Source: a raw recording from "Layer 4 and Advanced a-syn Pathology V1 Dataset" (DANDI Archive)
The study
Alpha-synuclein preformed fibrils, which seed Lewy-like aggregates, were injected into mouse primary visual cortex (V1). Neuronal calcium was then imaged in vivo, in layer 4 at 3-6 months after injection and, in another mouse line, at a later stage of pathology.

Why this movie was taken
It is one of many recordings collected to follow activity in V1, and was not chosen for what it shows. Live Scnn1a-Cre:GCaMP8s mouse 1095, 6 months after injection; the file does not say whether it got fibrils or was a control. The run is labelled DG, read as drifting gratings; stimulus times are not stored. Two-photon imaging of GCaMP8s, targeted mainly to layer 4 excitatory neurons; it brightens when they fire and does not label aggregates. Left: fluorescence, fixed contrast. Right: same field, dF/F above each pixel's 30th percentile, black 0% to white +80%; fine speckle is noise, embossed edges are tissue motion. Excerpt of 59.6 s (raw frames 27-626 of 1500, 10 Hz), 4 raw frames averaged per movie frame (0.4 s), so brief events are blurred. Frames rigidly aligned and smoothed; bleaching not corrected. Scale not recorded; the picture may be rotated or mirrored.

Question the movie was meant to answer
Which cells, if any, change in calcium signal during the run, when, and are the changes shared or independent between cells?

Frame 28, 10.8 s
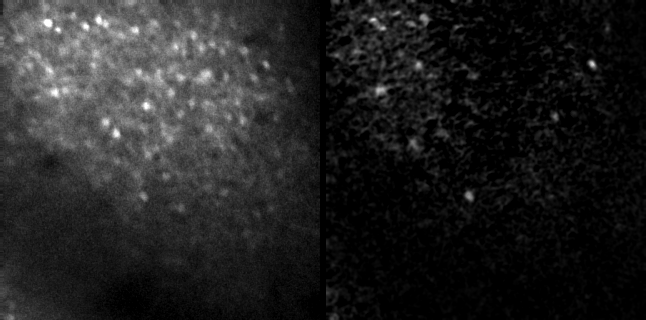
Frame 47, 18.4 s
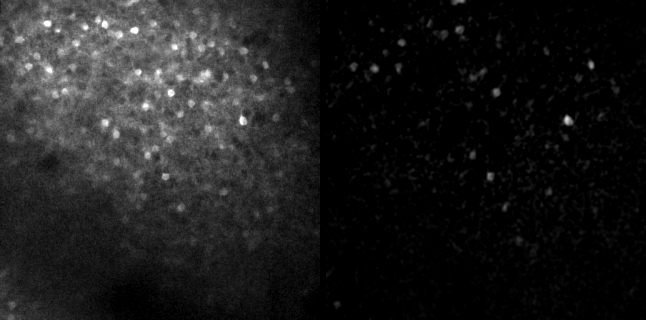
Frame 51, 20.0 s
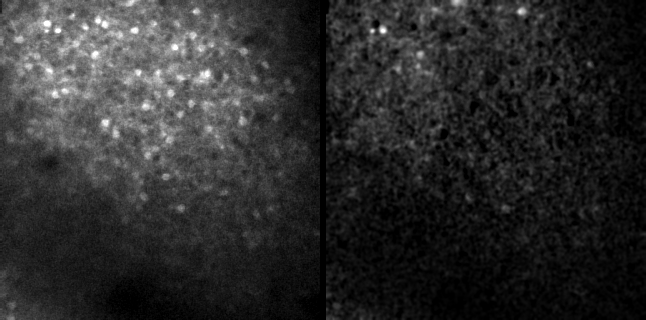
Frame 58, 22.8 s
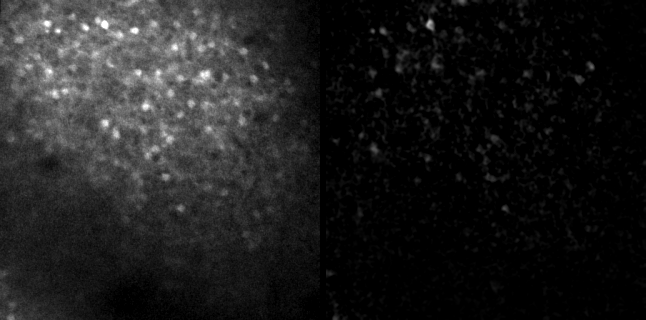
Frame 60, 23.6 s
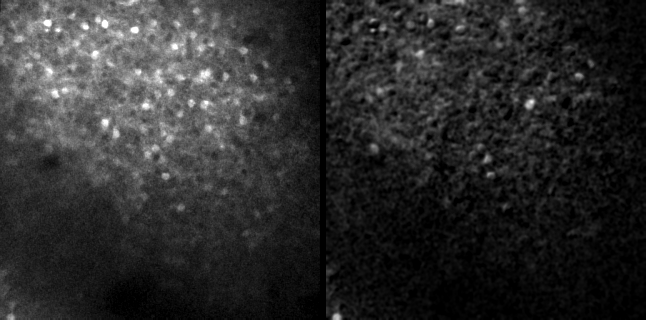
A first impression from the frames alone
One layer 4 neuron returns at a fixed phase of the 4 s rhythm, skips cycles, and peaks while shared neuropil is falling. Seen: this soma peaks at 6.4, 10.0, 14.0, 18.0 and 22.0 s. It is distinct again at 34.0 s and weakly raised at the same place near 54 and 58 s, all close to the same phase of a 4.0 s cycle. It is strongest at 14.0-14.4 s, as neuropil enters its trough. Inference: if successive cycles carry different gratings, a sharply direction-tuned cell should not answer five in a row. It may instead respond to an event common to every trial (onset, offset, grey interval), with gain gated by state. If the same grating repeats, or grating phase drives it, simple tuning could suffice. The late returns are weak and near tissue motion.

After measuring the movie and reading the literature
One visual cortex neuron fires late in trials
In a mouse visual cortex recording with a 4-second rhythm that probably marks stimulus trials, one neuron brightened in five successive cycles about 1.3 seconds later than the shared signal and then became unreliable, which fits an ordinary late or broadly tuned visual response.

What cannot be tested comes first. Stimulus times, direction order and behaviour are not stored, so no cause is shown for this cell's timing or its missed cycles.

The soma is real, and so is most of what the first reader saw in the first 24 seconds. A compact cell near the upper right of the labelled field brightens five times, at 6.4, 10.0, 14.0, 18.0 and 22.0 s, at the same place, after ring subtraction and with tolerance for small shifts. Each peak has a prominence of 5.6 to 17 noise units.

The 4 s clock is shared. Neuropil power peaks at 0.25 Hz in 4 of 4 grating movies from three mice and in 0 of 2 spontaneous ones. In raw recording time the four grating phases fall within about a second of one another modulo 4 s. That the clock is the trial is an inference, though a strong one.

The cell is late relative to this clock. It lags by 1.3 s (bootstrap 1.04 to 1.58), also against its own local ring, without its two largest events, and after 24 s. It is the only one of 30 strongly rhythmic cells in this movie, and one of 2 of 196 in four movies, above 1.0 s. Two others of the 30 are clearly late by 0.8 to 1.0 s, so it ends a tail and is not a separate class. Slow decay alone adds at most 1.0 s at this period, which the lower bound only just exceeds. The fitting part of the trial is late-sustained or offset; these data cannot say which.

Several measurements go against the original wording. Only 2 of 5 main peaks fall while neuropil is already low and falling; at 10.0 and 22.0 s it is at a high. The 14 s event is not clearly the largest. Late peaks are at 34.8, 46.0 and 54.8 s; cycle locking after 24 s is marginal (p = 0.06) and interval shuffling of all peaks gives p = 0.15. Rises occur in 8 of 15 cycles, unrelated to the population swing (r = 0.06). The cell was chosen by eye, so its p values flatter it. The excerpt covers well under half of the run.

The inference that a tuned cell should not answer five trials in a row assumes sharp tuning. The nearest paper opened, PMC7092962, reports broad layer 4 tuning, with the weakest direction still evoking about 24% of peak, and V1 responses vary with behavioural state. Neighbouring cycles showed no sign of ordered directions, a weak test.

I conclude that this is one late, variable layer 4 cell: most likely ordinary visual heterogeneity. Nothing links it to synuclein. The deciding test is the stimulus log with all 1500 frames and running or pupil data.

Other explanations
1. True OFF response to grating offset or grey onset whatever the direction: about 25%, a special case inside the best explanation. For: the peak sits where neuropil begins to fall. Against: the cell starts rising at phase 0.8-1.2 s, while neuropil is still high (fold average); on and off times are unknown.
2. Ordinary ON response delayed only by slow calcium or indicator decay: about 8%. For: decay adds lag. Against: a single exponential filter adds at most 1.0 s at a 4 s period (0.57 s for tau 0.8 s); the bootstrap lower bound is 1.04 s, though only just above, and that bound assumes the neuropil waveform is the input.
3. Direction tuning plus ordered or repeated directions: about 12%. Against, weakly: neighbouring cycles carry no more similar response vectors than shuffled ones in 4 of 4 DG movies (lag-1 p 0.40-0.95); with 14 cycles this cannot exclude it.
4. Spontaneous or state-driven bursts lined up by chance: about 12%. For: late locking p = 0.06, interval shuffle p = 0.15. Against: cycle-shuffle p = 0.0002; lag the same before and after 24 s (1.12 and 1.43 s, overlapping intervals).
5. Motion or neuropil artefact: under 3%. Fixed compact soma; ring subtraction and best-offset extraction keep the peaks.
6. A synuclein effect: cannot be assessed; injection status is not stated.

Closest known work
Nearest: PMC7092962 (opened by keyword), mouse V1 responses to drifting gratings by depth. Same: about 90% of layer 4 cells respond; broad tuning with a 24% baseline makes many successive responses ordinary. Differs: the passages read do not cover late phase. What is left as new is only one cell's 1.3 s lag and its waning. 
PMC4537103 (opened by keyword): delayed reactivation of V1 neurons hundreds of ms after a brief grating flash, contrasted there with the known OFF response. Same: late, grating-locked activity. Differs: layer 2/3, 17-50 ms flashes, late response orientation-tuned. 
PMC9481246 (opened by keyword): behavioural state changes the similarity of V1 responses between repeats. Could explain waning; no behaviour here. 
PMC6971207 (opened by keyword): layer 4 somatic calcium responses adapt within session for a familiar grating while neuropil responses grow. Same: soma and neuropil diverge. Differs: phase-reversing, trained over days. 
PMC8643497 (opened by keyword): synuclein fibril mice, somatosensory layer 2/3 hyperactivity; no grating responses in the passages read.

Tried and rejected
Motion: residual shifts up to 0.4 px and best-offset extraction do not remove the peaks. Neuropil leakage: ring subtraction leaves them; lag against the local ring is 1.22 s. Two large events driving the lag: dropping 8-16 s gives 1.49 s. Subtracting the population median to find sister cells was not trusted, because it can create late-phase residues; without it, many of the candidates peak at 1.2-1.6 s, near the shared peak. Apparent similarity of neighbouring cycles (lag-1 correlation 0.16 to 0.38) disappeared with a drift-resistant measure. Rise size vs population swing: r = 0.06. Same cell in the other 1095 DG run: different field.
Processing: averaging four raw frames limits timing to 0.4 s, and could blur or merge events but not create a 1.3 s lag or a soma-confined rise. The dF/F panel clips and was not used for timing. Temporal excerpt: only 15 of about 37 cycles were seen, so the early run of five may not represent the whole recording.

